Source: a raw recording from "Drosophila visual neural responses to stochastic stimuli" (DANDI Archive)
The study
The authors image neurons of the motion-detection circuit in the optic lobe of living fruit flies during visual stimulation. They alter ion channel expression in single cell types to ask how input timing sets the speed tuning of motion detection. T4 cells respond to moving light edges, T5 cells to moving dark edges.

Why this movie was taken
It is one of many recordings collected to compare control and manipulated flies. By its label (T4T5_GC6f_Mi1), this female is a genetic control carrying the Mi1 driver with no manipulation. T4 and T5 express GCaMP6f, brighter when calcium rises. Two-photon imaging, 930 nm. Left: fluorescence at fixed contrast. Right: dF/F against each pixel's 25th percentile in this clip, black -47.1% to white +390.1%, dim pixels damped. The clip covers 0 to 59.69 s in 195 frames, about 0.31 s apart, each averaging 4 raw frames (raw frames 1-780 of 11199; 13 Hz assumed, though a header says 3 Hz). Scale, orientation and the stimulus shown are not recorded. Frames appear already motion-corrected; 22 strongly shifted raw frames were moved back, so black margins and jumps can occur. Horizontal stripes or uniform flicker are probably stray stimulus light. The clip was not chosen for its content.

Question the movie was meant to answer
Does calcium in T4 and T5 cells change during the session, and if so, where and when?

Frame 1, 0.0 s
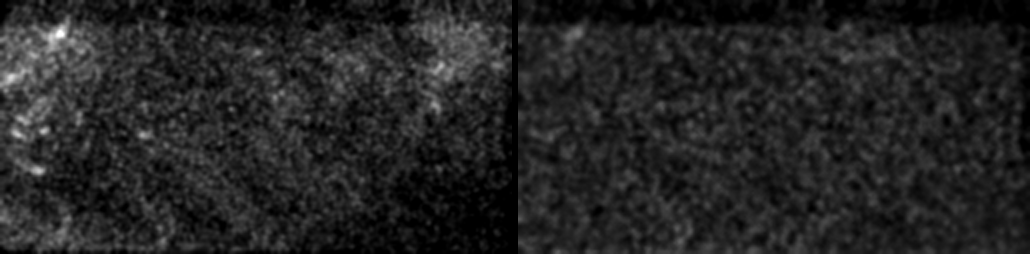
T4 and T5 are small columnar neurons that compute local motion direction in the fly's optic lobe. From other work, T4 dendrites lie in medulla layer 10, where cholinergic Mi1 and Tm3 supply fast excitation about brightening, glutamatergic Mi9 supplies an inhibition that lifts when light arrives, and GABAergic Mi4 and C3 supply further inhibition, with CT1 also contributing [PMC8891015]. T5 dendrites in the first lobula layer receive OFF signals from Tm cells. Both types compare neighbouring points at different delays, so an edge moving the preferred way depolarises them and opens calcium channels. Their axons sort into four lobula plate layers by preferred direction. Changing Mi1's channels could shift its timing and so T4's speed tuning; this fly has the driver but no manipulation, so it shows the normal circuit.

At the start, T4/T5 calcium is close to its resting level almost everywhere: dF/F is uniformly low and grainy, and the close-up contains no active arbor. Both types have cell bodies behind the lobula plate and send fibres through it and the chiasm to medulla or lobula [PMC6797552]. The diffuse patch at one end is therefore probably the cell bodies, the faint neuropil beside it the lobula plate, and the opposite edge, with its compact bright spots, the medulla and lobula side. Only one of those edge spots is slightly raised, which could be weak activity or noise. The frame alone cannot separate T4 from T5.

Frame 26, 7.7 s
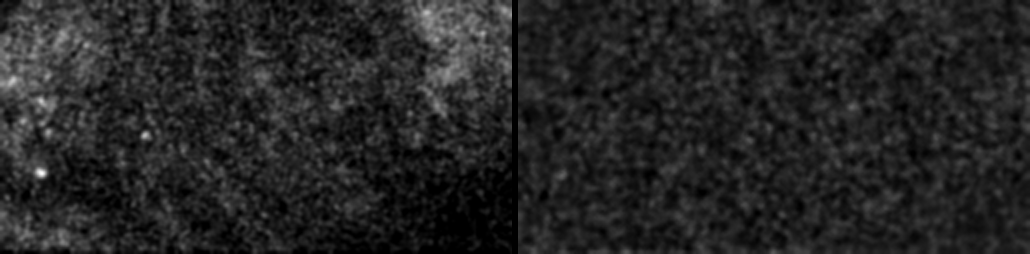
T4 and T5 stay near resting calcium through this interval, with no sustained or travelling rise in dF/F. The compact spots at the edge keep their places while flickering from frame to frame, so they are probably neurites or terminals with high resting GCaMP6f rather than newly active cells.

The slightly raised spot in the opening frame is gone by 1.2 s and does not return. GCaMP6f could decay that fast after a brief calcium rise, but the image also shifted between those frames, so the structure may simply have left the focal plane. I would not count it as a response.

In other work, T4 and T5 respond weakly to static scenes or uniform flicker, because neighbouring inputs must arrive in the right order. In T4, glutamate from Mi9, which is active in darkness, also helps hold the cell down through GluClα. The quiet therefore probably means no effective motion reached the imaged cells, though weak responses could be hidden in the noise.

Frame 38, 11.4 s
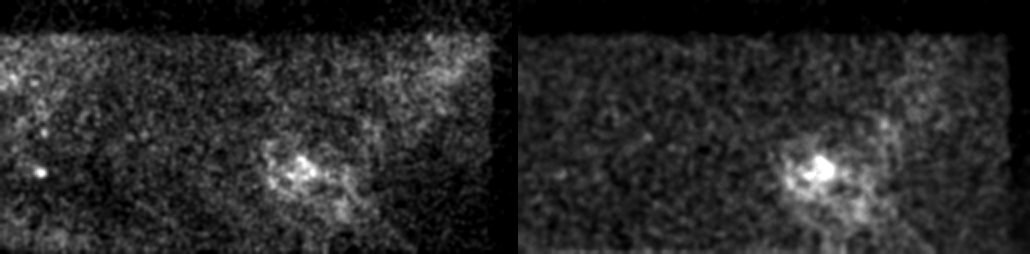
A local group of T4/T5 processes fires here, the first strong calcium signal of the clip. GCaMP6f stays at baseline through 10.8 s. At 11.1 s a small branched patch rises in the dim neuropil that is probably lobula plate. By 11.4 s the response has passed to processes nearer the compact spots, with a core near the top of the dF/F range, surrounded by a weaker mesh with a strand reaching toward the diffuse patch. The rise takes about 0.6 s or less, fast enough for synaptic drive opening calcium channels. A confined patch that moves on within 0.3 s would fit the terminals of neighbouring columns, reached one after another by motion in their preferred direction.

From about 9.8 s, shortly before this, the background rises a little across the whole field, even in the dark corner beyond the labelled tissue. That is probably stray light from a brightening screen rather than calcium. A bright edge entering the display would explain it, and would mainly drive T4. The frame jumps at 11.1 and 11.4 s, but once realigned the compact spots are unchanged and the diffuse patch stays in register, so a depth shift is an unlikely source of the signal.

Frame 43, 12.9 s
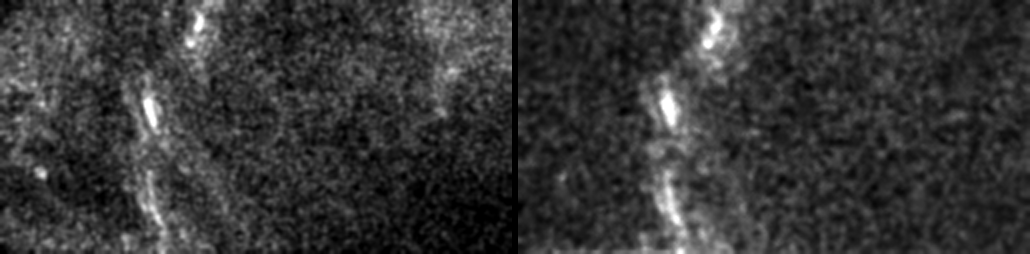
Calcium activity in T4/T5 now sweeps across the tissue, as if successive columns were recruited by a moving edge. The patch intensifies by 11.7 s, gives way to an oblique strand by 12.0 s, and by 12.9 s has become a broken chain of bright processes nearer the edge with the compact spots, while its original site is back at baseline. From 12.3 s two groups advance together: compact puncta, probably lobula plate terminals, and straight parallel fibres, probably running through the chiasm. They could be different compartments of the same columns. Because the optic lobe is retinotopic, neighbouring columns firing in turn would produce such a front.

The compact spots stay put throughout, so the tissue is not sliding. The core falls to about a third of its peak within 0.3 s and is near baseline after 0.6 s. GCaMP6f decays with a half-time of roughly 0.3 s in mammalian dendrites [PMC5138832], so a brief calcium pulse can account for this.

The uniform background reaches a higher plateau by about 12 s, as if the screen had stayed bright behind the edge. That favours T4 as the cells responding, though the stimulus itself is not recorded.

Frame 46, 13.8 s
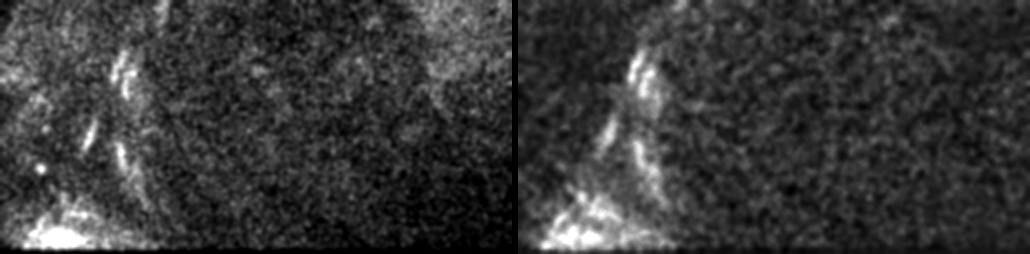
The T4/T5 calcium front keeps advancing toward the edge with the compact spots, and a much larger group of processes joins it. Neighbouring processes take turns: one bright at 12.9 and 13.2 s has dimmed sharply by 13.5 s, just as a strand beyond it peaks, and by 13.8 s a separate oblique process lights up farther along. The compact spots move only slightly, so this looks more like sequential activation than sliding tissue, as expected if an edge crosses one column's receptive field after another.

Near the frame border, tissue at baseline at 12.9 s begins to rise at 13.2 s, is strongly raised by 13.5 s and develops a mesh of fine processes by 13.8 s. The active fibres run toward this dense field from the lobula plate, so it is probably medulla layer 10, where T4 dendrites are excited by Mi1 and Tm3. T4 fibres do run through the chiasm to that layer and back [PMC6797552]. Dendrites, fibres and terminals of T4 columns would then be rising together as a bright edge passes. The opposite end stays quiet.

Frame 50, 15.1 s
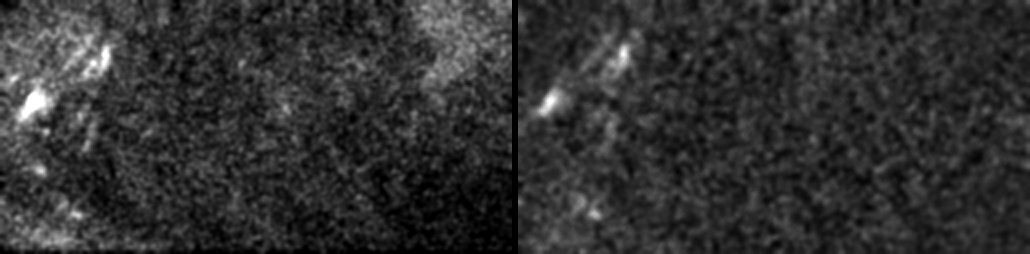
The T4/T5 calcium front is passing out of the middle of the active zone and has reached processes nearer the edge with the compact spots. Recruitment remains ordered: the trailing strand fades first, by 14.5 s, the oblique process seen at 13.8 s peaks at 14.2 to 14.5 s and has dropped to about a quarter of its peak by 15.1 s, and a new compact structure beyond it appears at 14.8 s and brightens by 15.1 s. The field at the frame border, probably T4 dendrites, also empties, leaving two puncta that outlast the mesh before they fade.

The oblique process rises and falls in place over about 1 s while the resting spots stay close to their positions, which fits a calcium pulse better than bright processes sliding through the plane. Brief excitation as an edge crosses each column, followed by calcium clearance and GCaMP6f unbinding, would probably give such a pulse. The quiet opposite end shows that the pulses are local and not part of a global light change.

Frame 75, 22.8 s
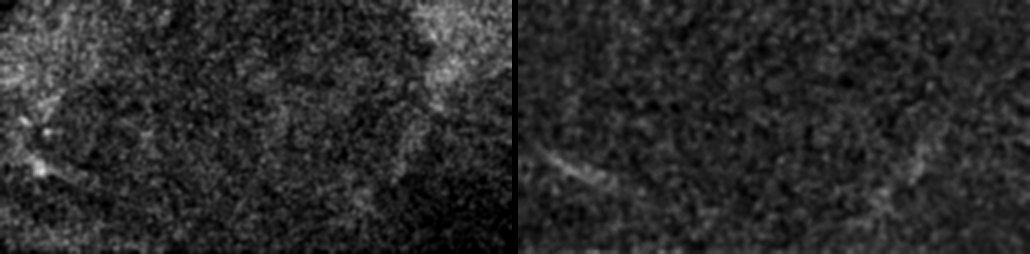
T4/T5 calcium returns to rest after the sweep, then rises weakly at two widely separated sites. The bright processes near the compact spots are back at baseline by 16.3 s, as expected once excitation stops, calcium is cleared and GCaMP6f releases it. A faint strand near the diffuse patch at that moment could be a last, weak response, but it is gone by 17.5 s.

The rest of the field does not return to its earlier level. Until about 22 s it stays slightly and evenly brighter than before the sweep, including the dark corner beyond the labelled tissue, so this is probably stray light from a screen left bright rather than raised calcium. A bright edge would leave the screen like this, which again points to T4 for the first sweep. Steady brightness then evokes no local response, as expected of cells that need motion.

At 22.2 s a thin process begins to brighten beside the lowest compact spot. By 22.8 s it is clear, and a broader, fainter strand has appeared below the diffuse patch, at the end that stayed quiet during the sweep. The middle stays dark. Motion could be driving two compartments of T4/T5 columns, a fibre near the medulla and lobula side and terminals in the outer lobula plate.

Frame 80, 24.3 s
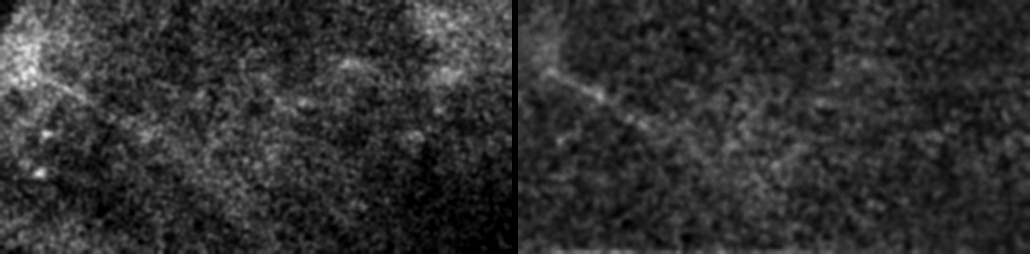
T4/T5 calcium develops into a second episode, which recruits different processes in turn. At the far end the strand below the diffuse patch peaks at 23.1 s, a patch inward of it follows at 23.4 s, and activity then reaches the other side of the lobula plate and its middle by 24.0 s. Beside the compact spots the oblique fibres step over in the same way: the one at the lowest spot fades after 23.1 s, one farther in is active at 23.7 s, and at 24.0 to 24.3 s a long, straight line runs to tissue by the upper spots, which brightens with it. The overall travel is from the far end toward the compact spots, as in the first sweep, so an edge moving the same way is probable.

The cells involved probably differ. The raised background, stray light from the screen, falls during these seconds, as a dark edge would make it. The active fibres cross the chiasm obliquely toward what is probably the lobula, the route of T5. This would be an OFF response, weaker than the first sweep.

The frame jumps at 24.0 s, but the realigned spots and diffuse patch match their resting appearance, and the line persists at 24.3 s in restored alignment. A depth shift is therefore not needed to explain it.

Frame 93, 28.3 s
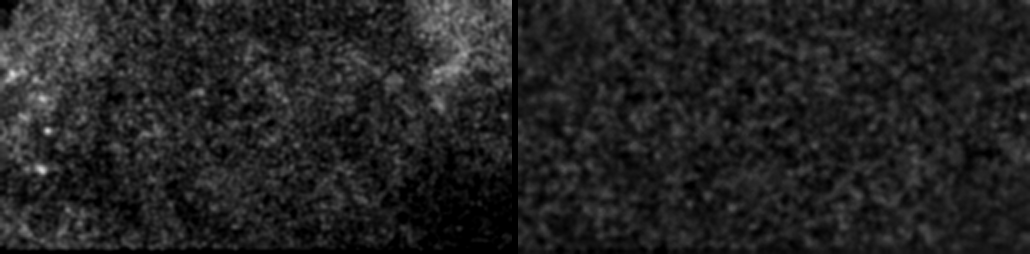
The second T4/T5 episode runs to its end and calcium falls back to rest. The long line and the tissue at its outer end fade by 24.9 s, when thin processes of a different orientation are weakly raised between the middle and the compact spots. These lie where fibres fired in the first sweep, so the same bundles are probably active again, more weakly. Activity then moves toward the compact-spot end: by 26.2 s a short process and the corner of the border field, probably medulla, are raised. The corner roughly doubles in dF/F, peaking at 26.2 s and fading by 27.4 s, when the field is close to uniform.

This late step keeps the direction of the first sweep, again as if one edge crossed the retinotopic map. Activity on the medulla side could be a weak T4 response to it, or fibres of other columns passing there. The compact spots keep their places and appearance, so a change of depth is not needed.

The uniform background also returns to the level it had before the first sweep, as if the screen were dark again. The quiet that follows suggests discrete episodes, probably because effective motion had stopped.

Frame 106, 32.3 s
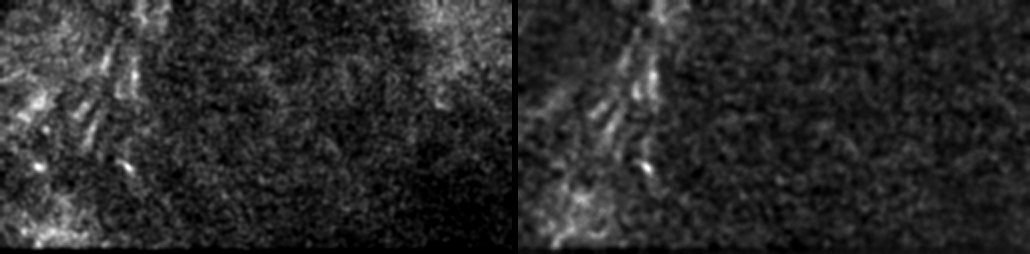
T4/T5 neurons stay at rest through 31.1 s, then begin a third episode of calcium activity. At 31.7 s a group of processes brightens beside the upper compact spots. By 32.3 s that group has largely faded in dF/F, while several roughly parallel processes farther in, a bright punctum and a mesh of neuropil near the frame border have risen together. The parallel strands are probably fibres of neighbouring columns, and the mesh T4 dendrites in medulla layer 10.

These are the same processes that fired last in the first sweep, now firing first and in reverse order. Such a match makes a chance shift of new structures into the plane unlikely. The diffuse patch holds its place, the lowest spot moves only slightly, and the middle and opposite end stay quiet, so sideways drift or a global light change does not explain the rise.

The spread from this edge inward runs opposite to the first sweep. An edge moving the other way, driving T4/T5 subtypes with the opposite preference, could produce it, although only a few frames show the direction so far.

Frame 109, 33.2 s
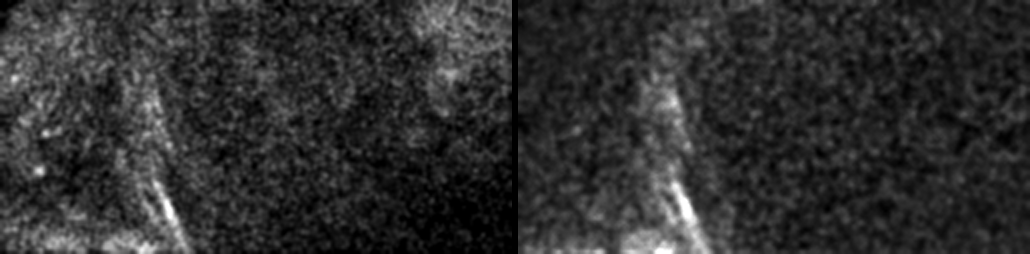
The third episode continues as an ordered inward wave of T4/T5 calcium, away from the compact spots. The outer parallel processes fade first, mostly by 32.9 s. A process farther in peaks at 32.6 s and dims within about 0.3 s, then two thin parallel neurites appear beyond the punctum at 32.9 s, one nearing the top of the dF/F range at 33.2 s. The border mesh peaks at 32.6 s, then its brightest part moves inward to the base of these neurites, so mesh and neurites may be linked parts of the same columns.

The lowest compact spot stays in place while activity moves past it, which argues against sideways sliding, though a small margin shift at 33.2 s leaves depth movement possible. Four time points now support a direction opposite to the first sweep. An edge moving the other way, driving T4/T5 subtypes with the opposite preference, would probably produce this, but the stimulus and the subtypes are unknown.

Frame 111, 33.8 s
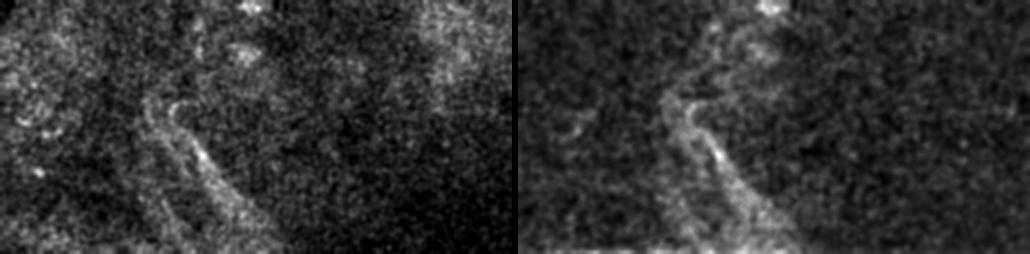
The inward wave of T4/T5 calcium continues, recruiting another set of processes farther from the compact spots. The neurite that was brightest at 33.2 s is still active at 33.5 s, when a second, roughly parallel neurite appears inward of it. By 33.8 s the first has faded to a faint strand, while the second has brightened and can be followed from a hooked end into a spreading band of fine strands. The strands run where parallel fibre bundles are visible at rest, so they are probably T4 fibres in the chiasm, curving between medulla and lobula plate, rather than an arbor. The hook would be a bend in that path.

Compact bodies at the opposite frame border also rise from 33.5 s, probably terminals in the lobula plate reached by the same columns.

The overlap between neurites suggests successive columns being driven, probably by a moving edge. The uniform background also begins to climb from about 33.2 s, as it did around the first sweep, which suggests a brightening screen and so a bright edge acting on T4. The lowest compact spot stays put and the far diffuse patch stays at baseline.

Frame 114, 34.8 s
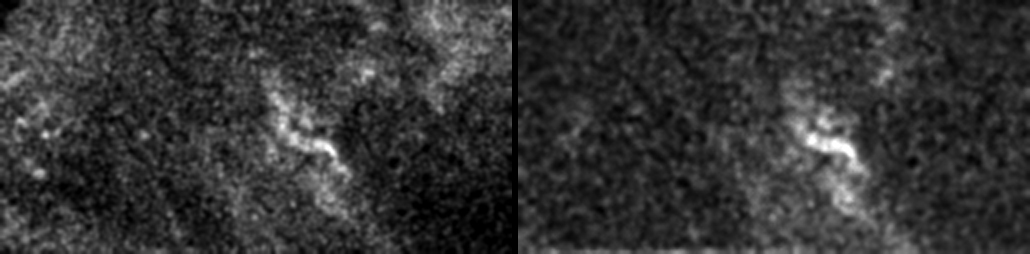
The inward wave of T4/T5 calcium reaches the middle of the field, and its strongest signal passes from thin neurites to thicker, beaded processes. The hooked neurite gives way by 34.2 s to a fainter bundle of parallel strands, which fades through 34.5 s and is nearly gone by 34.8 s. Meanwhile the compact bodies near the opposite border are followed farther in by a chain near the top of the dF/F range at 34.5 s, then by a winding process and weaker spots toward the diffuse patch. The beading and the position beyond the fibre bundles fit terminals in the lobula plate, where T4 and T5 axons end by preferred direction.

An edge moving across successive columns would probably produce this order, now sustained for about 3 s. The compact spots and diffuse patch hold their places, which argues against drift. The chain halves in about 0.3 s and is close to baseline by 35.1 s, which the decay of GCaMP6f can follow, so no depth movement is needed.

The background keeps climbing over these frames, even in the dark corner beyond the labelled tissue. A bright edge filling more of the screen would do this, and it again favours T4.

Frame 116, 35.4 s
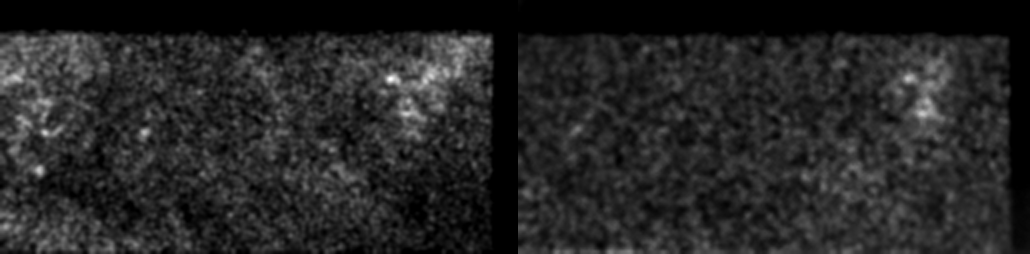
The inward wave of T4/T5 calcium leaves the middle of the field and reaches its last processes, beside the diffuse patch at the far end. The winding process falls from near the top of the dF/F range to a thin arc and a short segment in faint neuropil haze by 35.1 s, and is back at baseline by 35.4 s. Meanwhile the inner border of the diffuse patch rises at 35.1 s and stays raised at 35.4 s, when it has sharpened into a few puncta. If the patch is the cell-body layer, these would be terminals or varicosities at the outer side of the lobula plate.

This handover continues the same order for nearly 4 s, across most of the imaged tissue, as a moving edge crossing the retinotopic map would probably produce.

The frame jumps at 35.1 and 35.4 s, much as it did at 11.1 and 11.4 s, when activity lay in the same part of the lobula plate. That coincidence suggests the stored motion correction was misled by the bright signal as much as that the brain moved. The realigned compact spots look as they did before, so a depth change is not evident.

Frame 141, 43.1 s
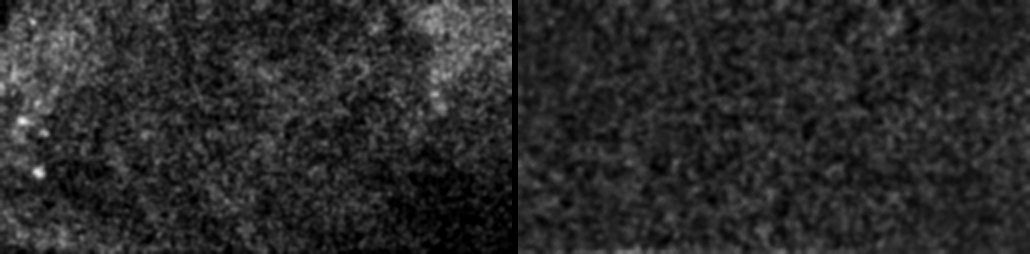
T4/T5 calcium returns to rest, ending the third episode, and stays there for more than 6 s. The puncta beside the diffuse patch have fallen to about a quarter of their rise by 35.7 s and fade over the next second, a pulse decaying where it arose, so the wave probably did reach the far end. Only a faint strand near the compact spots is raised at 36.6 s; it is absent by 37.8 s. From there no local process stands out from the grain. The diffuse patch and compact spots keep their resting fluorescence, so the neurons remain in view and have probably just lost their motion drive, with calcium cleared and GCaMP6f unbound.

The whole field nevertheless stays a little brighter than before the episode, including the dark corner beyond the labelled tissue. As after the first sweep, this is probably stray light from a screen left bright, and it would make this another response to a bright edge, carried mainly by T4. Steady light does not hold calcium up in these cells.

This long silence supports discrete, probably stimulus-driven episodes. A faint patch near the diffuse patch at 43.1 s is close to noise.

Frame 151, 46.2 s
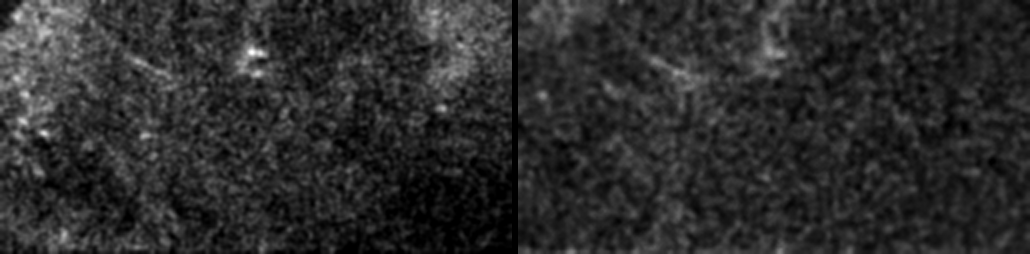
T4/T5 calcium stays at rest through 44.0 s, then begins a fourth episode between the compact spots and the middle of the field. The faint patch at 43.1 s is gone by 43.7 s, so it was noise. A single punctum brightens from 44.3 s, is strong at both 44.6 and 44.9 s and has almost gone by 45.2 s. It stays in one place through that pulse, which fits a terminal or varicosity firing, perhaps ahead of the rest.

A weak strand follows near the frame border at 45.5 s, and by 46.2 s a thin oblique process ending in faint branches is active, with a cluster of compact bodies farther in and a first slight rise in the tissue by the upper compact spots. The oblique process could be a fibre crossing the chiasm and the cluster its terminals or those of neighbouring columns in the lobula plate, driven together by motion.

The raised background has begun to fall by 45.5 s, as it did in the second episode. A dark edge entering a bright screen would explain this and would drive T5. The far diffuse patch shows no clear rise, and no direction of travel can be read yet.

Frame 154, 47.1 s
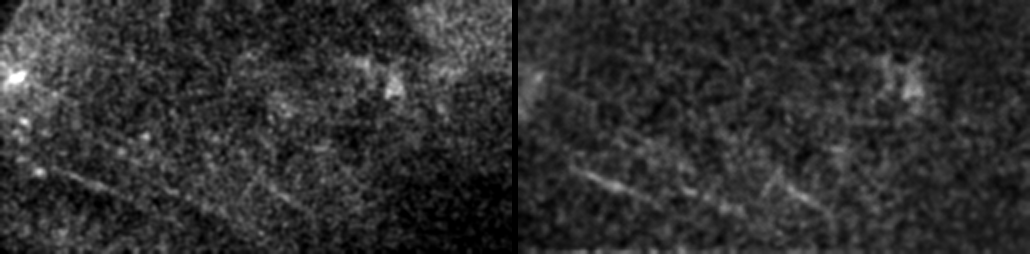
The fourth T4/T5 episode spreads as an ordered set of oblique fibres joined to tissue beside the upper compact spots. At 46.5 s a thick oblique process nears the top of the dF/F range and that tissue flares. The flare was already beginning at 46.2 s, and it declines smoothly through 46.8 and 47.1 s. The same tissue brightened in the second episode but not in the two strong sweeps. It is probably the first lobula layer, where T5 dendrites receive OFF signals, and this would be the dendritic side of a dark-edge response.

The fibres step steadily from the upper spots toward the lowest one: a short one at 46.2 s, the thick one at 46.5 s, another lower at 46.8 s, and at 47.1 s a thin neurite from the lowest spot with a short one farther in. At the same time activity in the lobula plate passes from the compact cluster of 46.2 s, through puncta at 46.8 s, to a cluster beside the diffuse patch at 47.1 s. Both streams reverse the order of the second episode, so an edge moving the other way is probable.

Wide blank margins appear at 46.5 and 46.8 s because the frame jumps, but the realigned diffuse patch and spots stay in register, so the tissue had not obviously left the plane.

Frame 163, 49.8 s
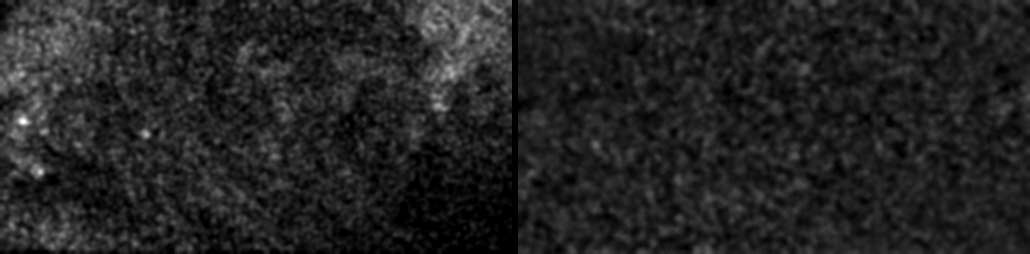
The fourth T4/T5 episode ends, with calcium back at rest throughout the tissue by 49.8 s. Its steadiest signal is the neurite beside the lowest compact spot: it peaks at 47.4 s, stays active in nearly the same place at 48.3 s, and fades through 48.6 and 48.9 s. That decline fits calcium clearance and GCaMP6f unbinding better than a process crossing the focal plane.

At the far end, activity passes along the border of the diffuse patch, from the cluster at 47.1 s to an arc at 47.4 s and then to the patch's outer tip at 47.7 to 48.0 s. Neighbouring terminals in the outer lobula plate, driven in turn by a moving edge, would probably produce this. The neurite near the compact spots is active at the same time, but one edge can explain both if they are fibres and terminals of columns with nearby receptive fields. In the second episode the same two sites fired together too, at its start; here they come last, so the order is reversed.

The uniform background, stray light from the screen, is back at its low level by 49.2 s. A dark edge that has darkened the screen would leave it so, and T5 is the likelier source of this episode.

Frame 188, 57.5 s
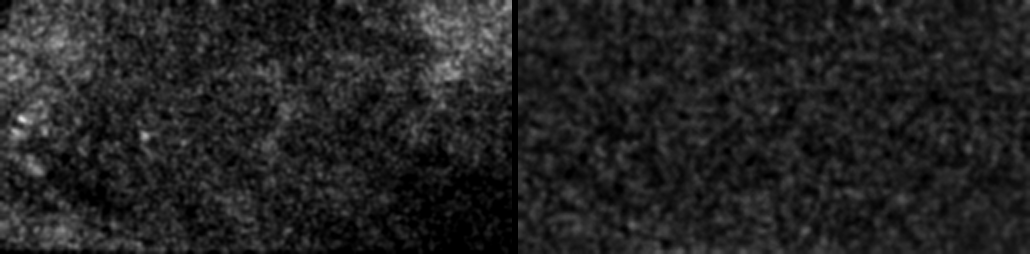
T4/T5 calcium stays at rest from 49.8 to 57.5 s, with no process, patch or front rising above the grain in dF/F. The few faint specks, such as those in the middle at 56.3 s, do not persist or spread, so they are noise. A flash lasting only a fraction of a second could have been missed, but not a sweep lasting several seconds like the earlier ones.

The neurons are still in view: the diffuse patch and compact spots keep their resting GCaMP6f. The cells have therefore probably lost effective motion drive rather than left the plane. The upper compact spot changes shape and the lower one blurs by 57.5 s, perhaps from a slight depth change, yet no neurite lights up. Small depth changes alone therefore probably do not produce the earlier episodes, although larger shifts could still have added to them.

The quiet gaps so far differ in length, about 4 to 8 s or more, so the episodes do not follow a simple fixed rhythm.

